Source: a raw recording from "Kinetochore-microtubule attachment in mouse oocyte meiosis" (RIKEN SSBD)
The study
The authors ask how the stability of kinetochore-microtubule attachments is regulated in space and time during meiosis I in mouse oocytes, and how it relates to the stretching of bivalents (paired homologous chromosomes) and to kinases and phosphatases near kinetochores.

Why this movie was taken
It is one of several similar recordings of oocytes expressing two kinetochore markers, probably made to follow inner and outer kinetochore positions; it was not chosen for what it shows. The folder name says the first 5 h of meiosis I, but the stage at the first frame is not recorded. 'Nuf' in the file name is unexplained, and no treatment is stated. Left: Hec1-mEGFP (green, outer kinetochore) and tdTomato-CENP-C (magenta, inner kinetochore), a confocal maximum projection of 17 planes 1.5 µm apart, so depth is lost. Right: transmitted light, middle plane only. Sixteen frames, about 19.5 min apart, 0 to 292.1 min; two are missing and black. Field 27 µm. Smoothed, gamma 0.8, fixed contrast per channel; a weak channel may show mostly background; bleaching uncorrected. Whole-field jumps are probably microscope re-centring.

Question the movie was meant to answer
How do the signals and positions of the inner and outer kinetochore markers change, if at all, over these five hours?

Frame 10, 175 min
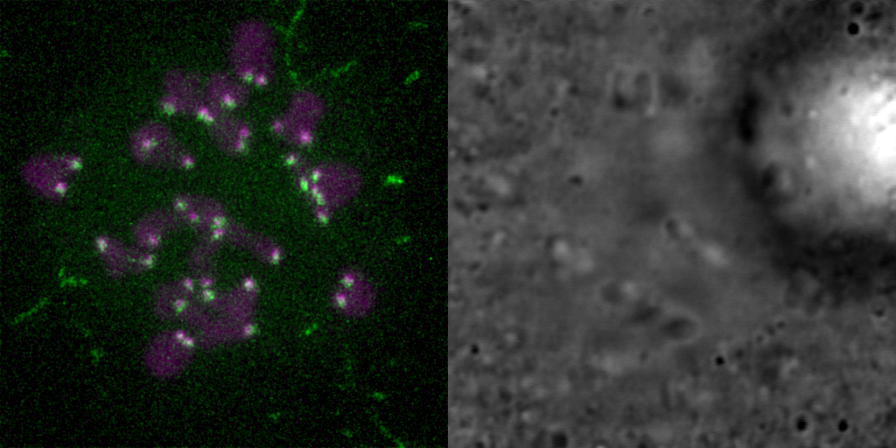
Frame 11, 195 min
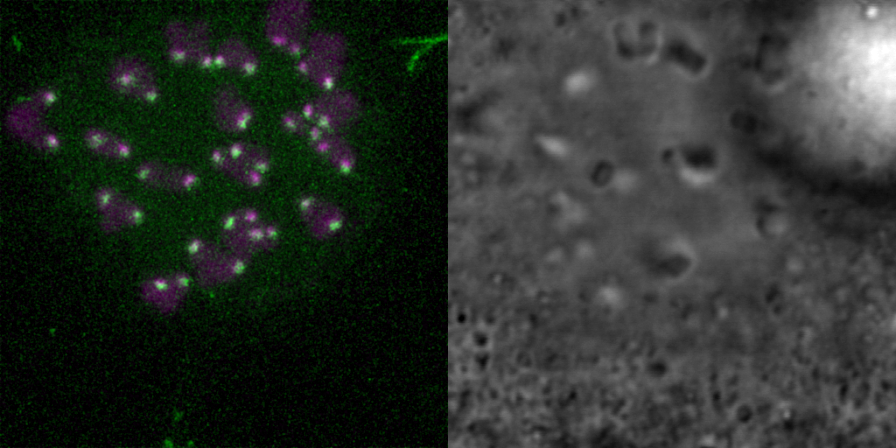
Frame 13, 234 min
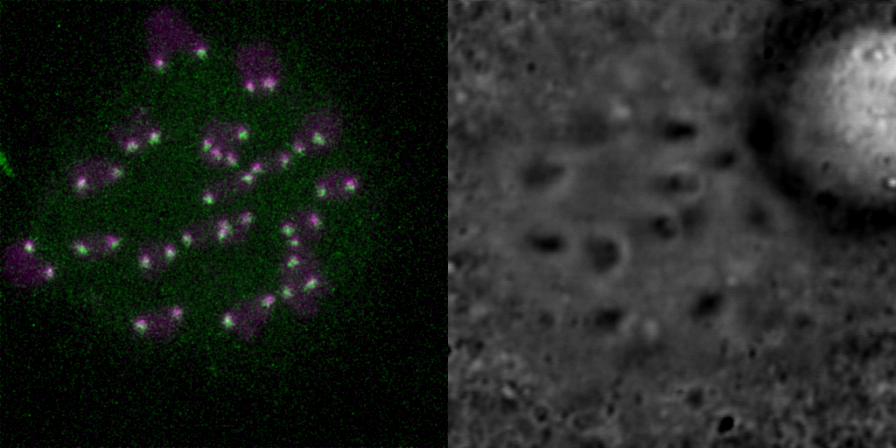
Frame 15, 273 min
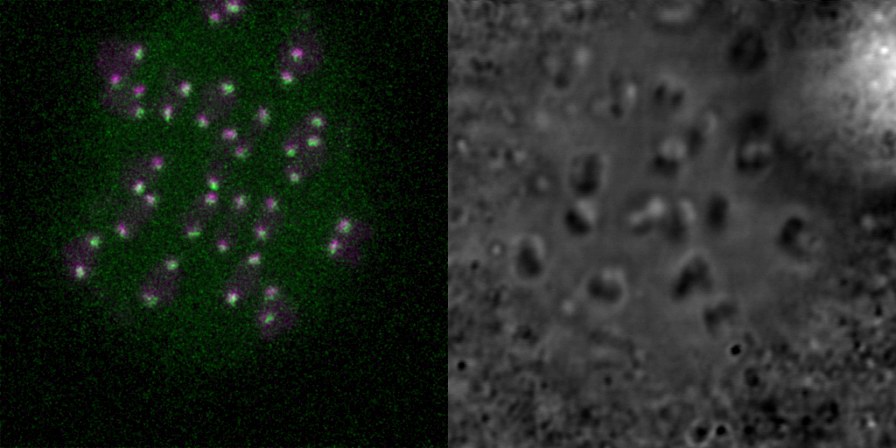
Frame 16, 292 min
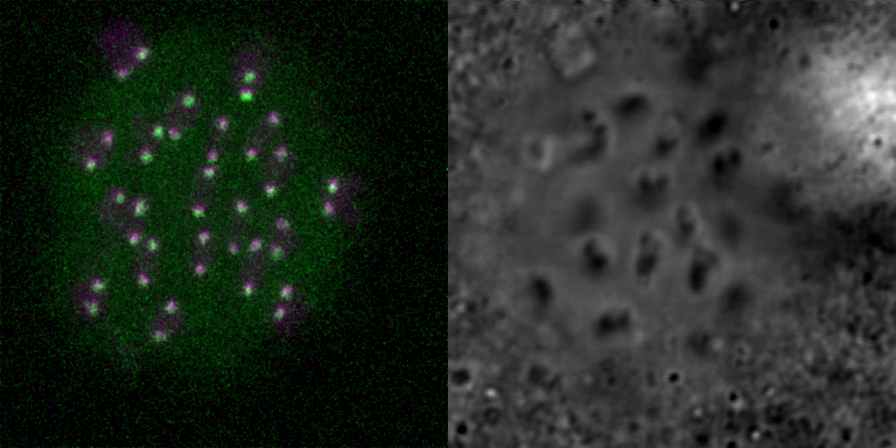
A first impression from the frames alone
The aligned bivalents rotate as one array before any plate or sustained stretching exists. Frames: most Hec1 pairs share one tilt at 234 and 253 min. By 273 min they have swung to a much steeper tilt, and by 292 min they are steeper still. The whole constellation turns in the same direction, while the bright cytoplasmic body beside it keeps roughly its place. Inference: a mechanically coherent spindle forms early enough to turn as a unit, although kinetochore pairs are still only about 1-3 µm apart and spread along the axis. Rotation is usually discussed for later spindles. The drive could be cytoplasmic actin, residual cytoplasmic microtubules, or uneven motor forces during pole sorting. The earlier axis change (195 to 234 min) spans a missing frame and is less certain.

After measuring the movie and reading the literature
Chromosome pairs briefly out-turned their array
In one mouse egg cell building its first division spindle, most paired chromosomes swung the same way, and in one of three 20-minute steps 14 of 16 tracked pairs turned more (about 28 degrees on average) than the group of chromosomes did (about 9 degrees), as if pivoting in place, while in the other two steps pairs and group turned together within error.

The decisive test, a fit to the original z-stacks, could not be run: only projections are available. The mismatch described here rests on one interval of three, in one oocyte.

A mouse oocyte begins its first division without centrosomes; a round microtubule mass slowly becomes bipolar while twenty bivalents sit scattered through it. The first reader saw most bivalents share a tilt and swing to a steeper one, and inferred a coherent spindle turning as a unit.

The swing is real. The mean bivalent axis goes 14, 28, 58, 72° from 234 to 292 min, with high order (R 0.83-0.95) and no plate: bivalents are spread as far along the axis as across it.

Does the array turn equally? Registering the blurred chromatin image gives 6, 10 and 16°; matching bivalent centres gives about 5, 10 and 15-20°. Both beat mirrored or scrambled controls. Following matched bivalents, pairs and array turn together within error at 234-253 min (10 of 15 out-turn it, p 0.14) and 273-292 min (7 of 18, p 0.44). At 253-273 min they do not: 14 of 16 bivalents out-turn the array, median excess 20°, p 0.0003. So the rigid-unit reading fits two intervals and fails in one.

Could projection have produced this? I compared one in-plane rotation, one 3D rotation with free tilt, and separate turns for array and bivalents. For 253-273 min separate turns win (BIC 125 against 139 for 3D and 142 in-plane); for the other two, one in-plane rotation wins. Projection is disfavoured, not excluded: the depth spread was assumed, and one strained affine fit removes the excess. Averaging is not the cause, because individual bivalents show it. Frame loss is not either: all four frames used are present and consecutive apart from the 234-min frame following a gap.

What is seen is the swing, the array's turn and the one mismatch. What is untested is the cause. I infer that the axis of a nearly round spindle shifted within the array. The bright body moved slightly the other way, arguing against whole-oocyte roll, but granules could not be followed.

Against my reading: no clean replicate. One other movie showed an axis change of -15° without array turn, confounded by tilting into depth; another showed no significant change before its pairs went end-on. Two more were not comparable. A trend for inner bivalents to turn more vanished with all pairs.

The nearest paper opened, PMC7253481, describes repeated reorganisation before stable bipolarity. What is left as new is the comparison of array turn with bivalent turn. The source paper's full text was not available.

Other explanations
1. One rigid spindle turning as a unit (first reader). For: preferred by BIC in 2 of 3 intervals; at 273-292 min 18 bivalents fit 16.6° with rms 0.85 µm, median bivalent turn 14.1°. Against: 253-273 min, array 9°, bivalents 27-30°, no array peak near 30°. As an in-plane rotation through all three intervals: about 7%.
2. Rigid 3D rotation about a tilted axis, made to look non-rigid by projection. For: depth is lost; one affine fit (rotation 19.7°, stretch 1.21/0.92, 14 pairs) leaves no excess. Against: the 3D-rigid model loses by 14-17 BIC units and needs a shared out-of-plane bivalent length of about 4 µm, twice the in-plane length; the larger residual scatter (0.92 against 0.60 µm) lies along 49°, not the roughly 130° expected of such a tilt (inference). The model assumes depth SD 4 µm, independent of position. About 20%.
3. Whole-oocyte roll. For: neither granules nor cortex could be tracked. Against: bright body moved about 6° the other way. It also would not explain the mismatch. About 8% as the cause of the array turn.
4. Wrong pairing or matching. For: 18-20 bivalents crowd an 18-20 µm disc and residuals (about 1 µm) are not small. Against: axis means need no tracking, image registration needs no pairing, and jackknife never takes the excess below 16°. About 10% for the mismatch.
5. Stage re-centring is translation and cannot change angles; excluded.

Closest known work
NEAREST: PMC7253481 (passages opened). Mouse MI microtubules make multiple attempts to reorganise an apolar/multipolar mass into a stable bipole (3.4±1.3 h after NEBD). Same stage and unstable organisation; passages read do not compare bivalent turn with array turn. Left as new: that comparison, with one mismatched interval in one oocyte.
PMC6063951 (passages opened): bivalents rotate relative to the spindle axis 2-6 h after NEBD; differs because single driving bivalents flip, not most pairs together.
PMC12457643 (passages opened): spherical-to-bipolar elongation; axis defined per time point by PCA of chromosome positions; axis drift not reported in passages read.
PMC12214816 (passages opened): kinetochore-driven bipolarization before stable attachment; no axis-rotation result in passages read.
PMC5797964 (passages opened): bipolar at 4.5 h after NEBD with aMTOCs unsorted; possible mechanism only.
PMC11423871 (passages opened): spindles often rotate by degrees in 30 min and are registered out.
PMC8448345 (abstract only): meiosis II spindle rotation; different stage and geometry.
PMC4501430 (word search only): no match for rotation or spindle axis.
PMC8024892 could not be opened.

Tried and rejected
Could not be run: fit to original z-stacks, shorter sampling, tubulin, MTOC, actin or cortex markers. Came out against: mismatch absent at 234-253 and 273-292 min; inner-turns-more trend vanished with all 16 pairs; no clean replicate. Dropped: automatic pairing misread frame 16 (R 0.26 against 0.94 by hand). The first matching score did not clearly beat its mirror for 253-273 min; a one-to-one score with 24 nulls and image registration did. Direct matching across 39 min (253 to 292) was not identifiable. The zone's long axis turned 20→46→79→78°, but it is nearly round and touches the frame edge in some frames. Granule registration failed. Frames at 195 min and earlier were too disordered (automatic R 0.47 or below).

